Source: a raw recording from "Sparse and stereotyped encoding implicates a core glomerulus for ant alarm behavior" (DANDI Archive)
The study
The authors image odour-evoked calcium responses in the antennal lobe, the brain's first smell centre, of living clonal raider ants (Ooceraea biroi). They ask how alarm pheromones are represented across its glomeruli and how alike this is between individuals.

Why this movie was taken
It is one of many recordings in which ants received alarm pheromones, general odorants or paraffin oil (negative control). Here a 92-99-day-old adult worker gets the alarm pheromone 4-methyl-3-hexanol (12%) from 2.3 to 7.3 s. Olfactory sensory neurons express GCaMP6s (brighter when calcium rises); their axons end in the glomeruli. Two-photon imaging of the right antennal lobe; up is lateral, right anterior, though the picture may be rotated or mirrored. Left: fluorescence, dim planes brightened. Right: rise over baseline (largest dF/F among planes, against the first two volumes), black 0% or less, white +150%; falls are not shown. Maximum projection of 8 of 33 planes, 15 µm apart, 35-140 µm deep, so depths are merged. 40 frames, about 1.2 s apart, 0 to 47.18 s; 0.385 µm per pixel. Sideways shifts were corrected; bleaching and depth drift were not, and movement can cause speckle, patches or bright edges at right.

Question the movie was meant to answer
Does fluorescence in the antennal lobe change around the odour period and, if so, where, when and for how long?

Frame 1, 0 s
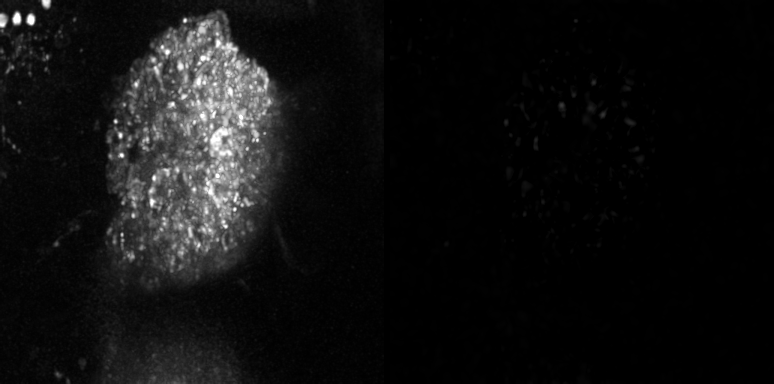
The antennal lobe is at rest, about two seconds before odour arrives. Its oval neuropil stands out from the dark surrounding brain because olfactory sensory neurons bring GCaMP6s into it along their axons from the antenna. The fine bright grains and short strands are probably axon bundles and terminal swellings, and the rings near the middle of the lobe probably outline glomeruli whose terminals crowd the rim. Merging depths blurs most other glomerular borders.

In insects generally, each sensory neuron expresses mainly one odorant receptor, and neurons sharing a receptor converge on the same glomerulus. Ants have several hundred glomeruli. When an odorant opens the receptor channels, spikes travel to the terminals, calcium enters, and transmitter excites projection neurons while local interneurons adjust the output. GCaMP6s here reports the sensory input, not those later steps.

The experiment asks which glomeruli 4-methyl-3-hexanol recruits, and for how long. Brightness now reflects indicator amount, axon density and resting calcium together, so a bright spot need not be an active one. The rise map holds only faint, scattered specks; as this volume is itself part of the baseline, these are best read as noise or slight movement, with no glomerulus-sized response.

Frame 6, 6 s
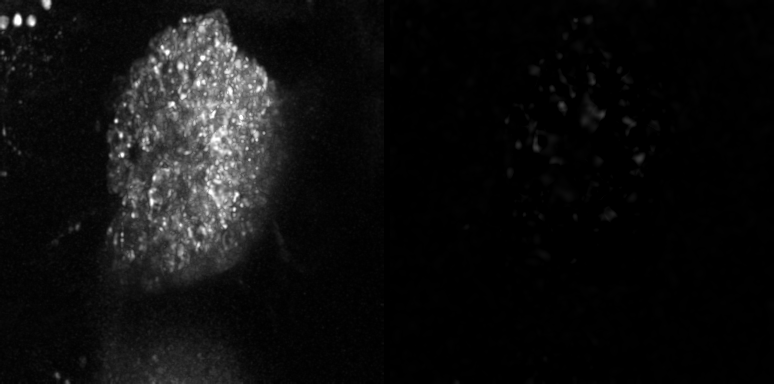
The sensory terminals give no convincing pheromone response in the first few seconds of the odour period; what rises here is better explained by movement. From 2 s, weak rises appear across much of the lobe as fine grains and streaks. In the same volume the bright ring in the mid-lobe loses its outline, while another ring nearby stays. A slight depth shift of the brain explains both, and paraffin oil alone gave this same ant a similar lobe-wide burst at the same moment.

By about 5 s a few rises merge into compact patches, the clearest near the lobe's centre, and most weaken by 6 s. In a second trial of the same dose in this ant the central place did not rise at this time, so a 4-methyl-3-hexanol receptor is an unlikely cause there. The valve is open, but vapour must still travel to the antenna and reach the receptors inside the sensilla. In a sister study of this ant, responses were typically not yet detectable in the first five volumes [PMC11265976]. The terminals are therefore probably still waiting for the odour.

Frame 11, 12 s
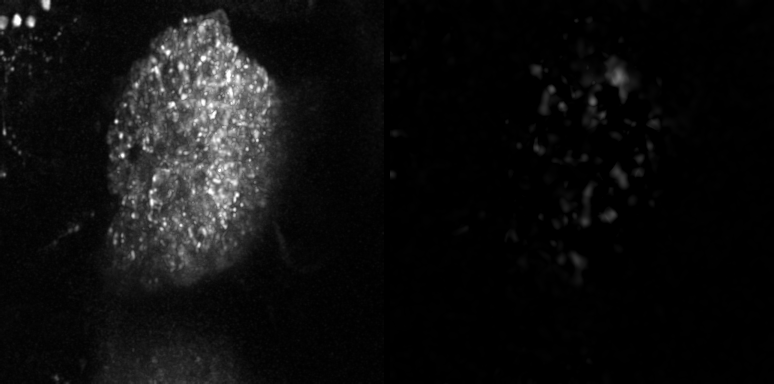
Sensory axons in one glomerulus-sized patch toward the lateral-anterior side of the lobe now respond to the alarm pheromone. Nothing is raised there at 7 s; by 8 s the patch is clear, and around 10 s its calcium signal peaks about 65% above baseline while the tissue also brightens in fluorescence. By 12 s it has begun to decline. A weaker patch near the medial end rises in the same volume and follows the same course, so axons of at least two glomeruli are probably recruited together.

Drift is an unlikely cause. A second trial of this dose in the same ant raised the lateral-anterior patch in the same place, to nearly the same height and at the same time, with the medial-end patch close to its place here, while paraffin oil produced nothing comparable at either. Three other ants also gave a strong lateral-anterior rise that began at 6-8 s.

Insect sensory neurons usually fire within a fraction of a second, so the shared delay probably reflects pheromone travelling from valve to antenna. An offset response fits less well, since in some of those ants the rise starts before the odour period ends. Small posterior-lateral rises also begin at 8 s, but one like them occurs with oil, so they are weaker evidence. Fine rises multiply across the lobe by 12 s, as slow depth drift would produce.

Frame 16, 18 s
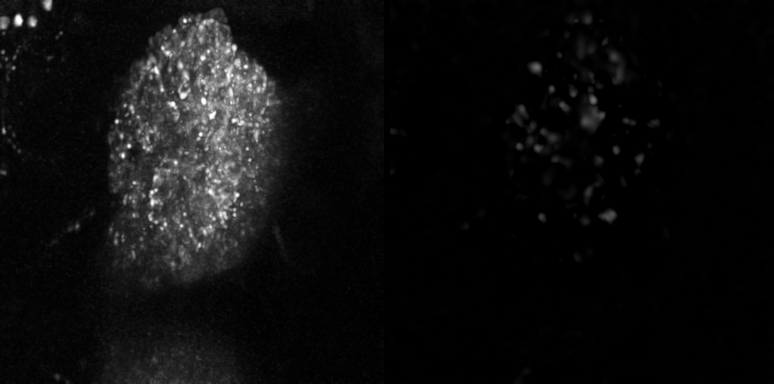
The sensory axons in the lateral-anterior patch are returning toward resting calcium: their rise stays clear at 13-14 s, falls to less than half its peak by about 16 s and is faint by 18 s. The medial-end patch fades alongside it. The repeat trial in this ant declined at nearly the same pace, so calcium clearance explains the fading better than drift. GCaMP6s itself decays over a second or so, so such a slow decline suggests calcium entry outlasting the odour, perhaps because pheromone lingers around the antenna. In carpenter ants, antennal-lobe projection neurons can likewise take several seconds to return to baseline after odour [PMC2841603].

The rest of the lobe does not follow this course. Between 13 and 15 s, rises appear on the probable posterior side, and the mid-lobe patch, in the same central place that rose weakly at 5-6 s and dipped at 7 s, broadens and persists. One posterior rise is ring-shaped and matches a ring of terminals that becomes sharper in fluorescence at the same time. Axons crowding a glomerulus's rim coming into focus would produce exactly this, so a slow tilt or depth drift of the brain is likelier than late recruitment in these places.

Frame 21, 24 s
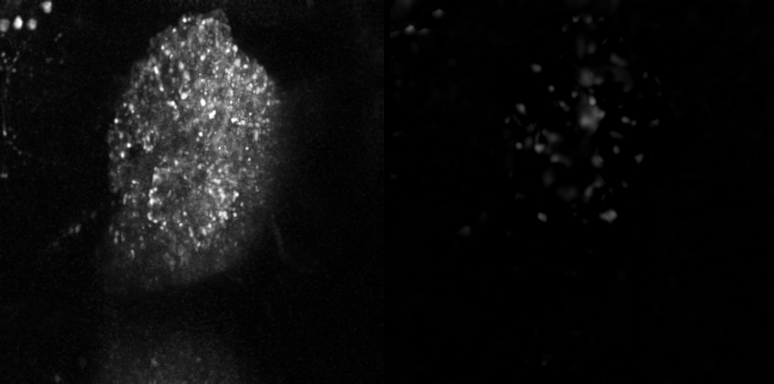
The antennal lobe shows no new odour-like response, and the axons that answered the pheromone are back near baseline: the lateral-anterior patch has almost merged into the background by 23-24 s, and the medial-end patch is gone. Their terminals have largely cleared the calcium, about 16 s after the odour period ended.

Elsewhere, weak rises swell together across the lobe, posterior, medial and along the anterior edge, reach their widest extent around 21-23 s and shrink by 24 s. Calcium entering many glomeruli so late, after the clear responders have recovered, would be surprising. The lobe's fine structure departs furthest so far from its starting appearance as the rises peak and then partly recovers, so a depth excursion of the brain is the likelier cause. Rises near bright bodies outside the lobe at 24 s support continuing movement.

The mid-lobe patch and a compact spot in the medial half outlast this swell. The patch is broad and glomerulus-sized, yet it lacks the decay of the lateral-anterior response, and in the repeat trial its place rose only weakly and briefly. It is therefore weak evidence of odour coding.

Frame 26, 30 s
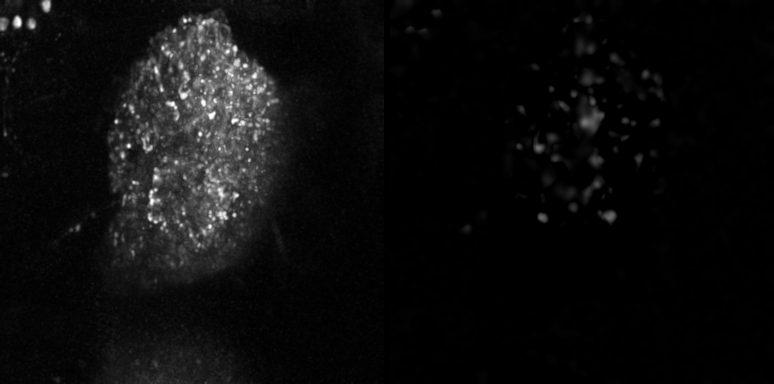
The sensory axons show no new odour-driven calcium response 17-23 s after the pheromone stopped. Small rises thin out across the lobe by 27-28 s, then return at 29-30 s, most clearly along the anterior edge and in the medial half. Bright bodies outside the lobe lose and regain their weak rises at nearly the same time. Spikes in olfactory axons should not affect those bodies, so slow movement of the whole brain in depth is the likelier cause.

The mid-lobe patch and the compact medial spot remain through this dip. For the patch, that slightly favours a real, lasting calcium rise in one or a few glomeruli, but a lasting depth offset from baseline, in tissue less affected by the small rocking, would look the same. Neither decays, as terminals clearing calcium after odour usually would. The lateral-anterior patch does not recover as a compact response, so nothing here suggests its axons were re-excited.

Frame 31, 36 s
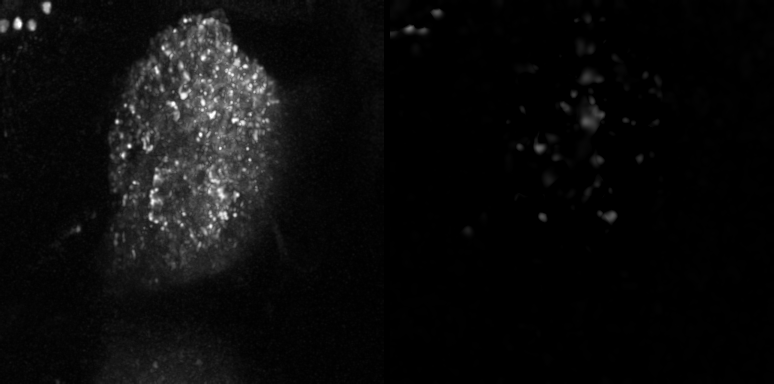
The sensory axons still show no fresh calcium response, and most of the remaining small rises in the lobe weaken gradually, especially along the anterior edge and in the medial half. Terminals slowly clearing calcium could contribute, but 24-29 s after odour ended, bleaching or renewed depth drift are at least as likely.

The bright bodies outside the lobe now behave differently: their rises dip around 34 s, then become stronger at 35-36 s while many lobe rises fade. My earlier point that the two move in step therefore holds only briefly. A tilt, which shifts different parts of the brain by different amounts in depth, could explain the divergence; a uniform shift fits less well.

The mid-lobe patch persists, somewhat dimmer, along with one compact medial spot. Such slow fading is compatible with lingering calcium in one or a few glomeruli, but equally with a lasting depth offset. The lateral-anterior patch does not return.

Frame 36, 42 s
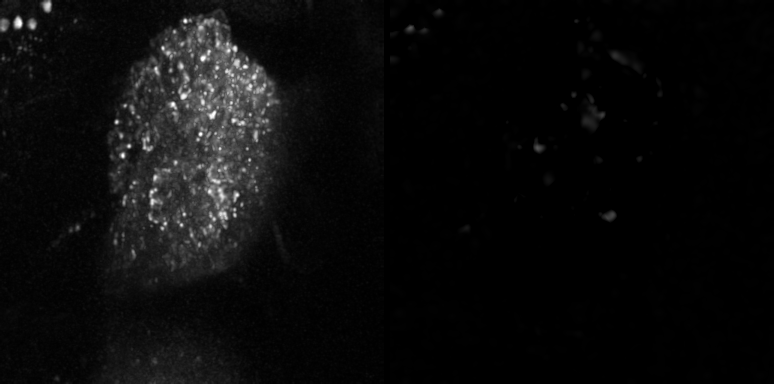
Most sensory axons show no new calcium response 29-35 s after the pheromone stopped, but a faint, elongated rise appears near the lateral-anterior edge of the lobe at 42 s. It lies roughly 10 µm further toward the lateral edge than the patch that answered the pheromone, and that patch itself stays at baseline. The pheromone-responsive axons have therefore not been re-excited. Spontaneous firing in other axons is possible, but one volume so late cannot establish it, and a streak near the lobe's edge suits movement at least as well.

Elsewhere small rises last until about 40 s, then fade quickly by 41-42 s; the bodies outside the lobe weaken at 41 s but recover a volume later. In the same seconds a curved strand, probably an axon bundle, dims although its neighbours hardly change. A slight depth shift back toward the baseline position would explain this better than many glomeruli clearing calcium together, and the lobe does come to look more like its starting state.

The mid-lobe patch dims but persists, as do a few compact spots toward the posterior and medial sides, so lasting calcium and residual depth offset remain unseparated there.

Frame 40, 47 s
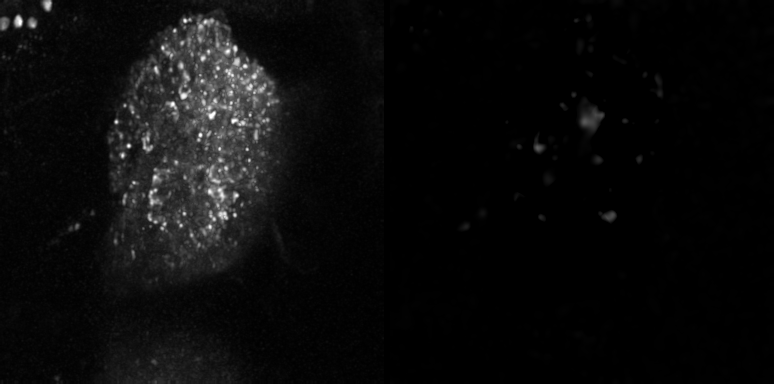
The antennal lobe ends the recording with its pheromone-responsive axons at rest: the lateral-anterior and medial-end patches show no rise. The fainter streak near the lateral-anterior edge fades within two to three volumes and is almost gone by 47 s, so brief movement at the lobe's edge, or at most a short calcium rise, explains it better than sustained excitation.

The mid-lobe patch strengthens again from about 44 s and widens slightly by 47 s, while the bodies outside the lobe lose their rises. Regrowth nearly 40 s after odour ended does not fit terminals simply clearing pheromone-evoked calcium. Spontaneous firing in those axons is possible, but local depth change remains likelier, since the compact medial and posterior spots stay in place and most grains barely change. Lasting patches also appear when this ant receives only paraffin oil.

Over the whole movie, the lateral-anterior rise from 8 to about 20 s, with its weaker medial-end partner, is the pheromone-evoked input. It returned in a repeat trial of the same ant and was absent with oil, whereas the late patches lack such support.

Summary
Olfactory sensory axons carry odour information from the antenna into the antennal lobe. In insects generally, axons sharing a receptor converge on one glomerulus, so a pheromone should raise GCaMP6s there. The lobe was quiet at 0 s. Weak, scattered rises at 2-6 s came as a mid-lobe ring of terminals lost its outline; paraffin oil gave this ant a similar early burst, so movement is the likely cause. Axons in a glomerulus-sized lateral-anterior patch then brightened by 8 s, peaked about 65% above baseline near 10 s and were back near baseline by 23-24 s. A weaker medial-end patch rose and fell with it. The same ant repeated this pair in a second trial, but not with oil, so pheromone-evoked calcium entry is the best reading. A mid-lobe patch rose weakly at 5-6 s, dipped, returned by about 11 s, persisted and strengthened again from 44 s, which does not fit simple clearance. Small rises swelled across the lobe at 21-23 s and came and went until about 40 s, as slow depth drift or tilt would produce. No lobe-wide response occurred.

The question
Yes. Fluorescence rises in a lateral-anterior glomerulus-sized patch and, more weakly, near the medial end. Both start between 7 and 8 s, about 5 s after the nominal odour onset, and peak near 10 s. The lateral-anterior rise falls below half by about 16 s and lasts 10-15 s in all; the medial-end rise is gone by about 20 s. The repeat trial matches in place and time, and three other ants also begin a strong lateral-anterior rise at 6-8 s. This agrees with the sparse alarm-pheromone responses reported in this species [PMC11265976]. The rises at 2-6 s, the later small rises and the lasting mid-lobe patch are not established as odour responses. Because depths are merged, the exact number of glomeruli needs single-plane traces.

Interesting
1. The lateral-anterior rise begins late and decays slowly in both trials of this ant. Transport from valve to antenna probably sets the delay, since in some other ants the rise starts before the odour period ends; lingering pheromone or prolonged firing may slow the decay. I am fairly confident that it is calcium, less so of the reason for its timing. Measured odour delivery, plus recordings from antennal sensilla, would test this.

2. The mid-lobe patch persists and then regrows without new odour. Its axons could be spontaneously active, or intrinsic modulation could alter their terminal calcium. I have low confidence, because a local depth offset looks the same: the repeat trial shows only a weak, brief rise there, and lasting patches appear elsewhere with oil alone. Imaging without odour, alongside a calcium-insensitive fluorophore, would separate them.

3. Terminals look ring-like in places, and by 24-47 s bead-like terminals outline a darker region in the medial half. Sensory input may crowd the rims of some glomeruli, leaving cores to other neurons. I am moderately sure of the pattern but not that each ring is one glomerulus, since depths are merged. Fixed-tissue stacks with synaptic and projection-neuron labels would show this.

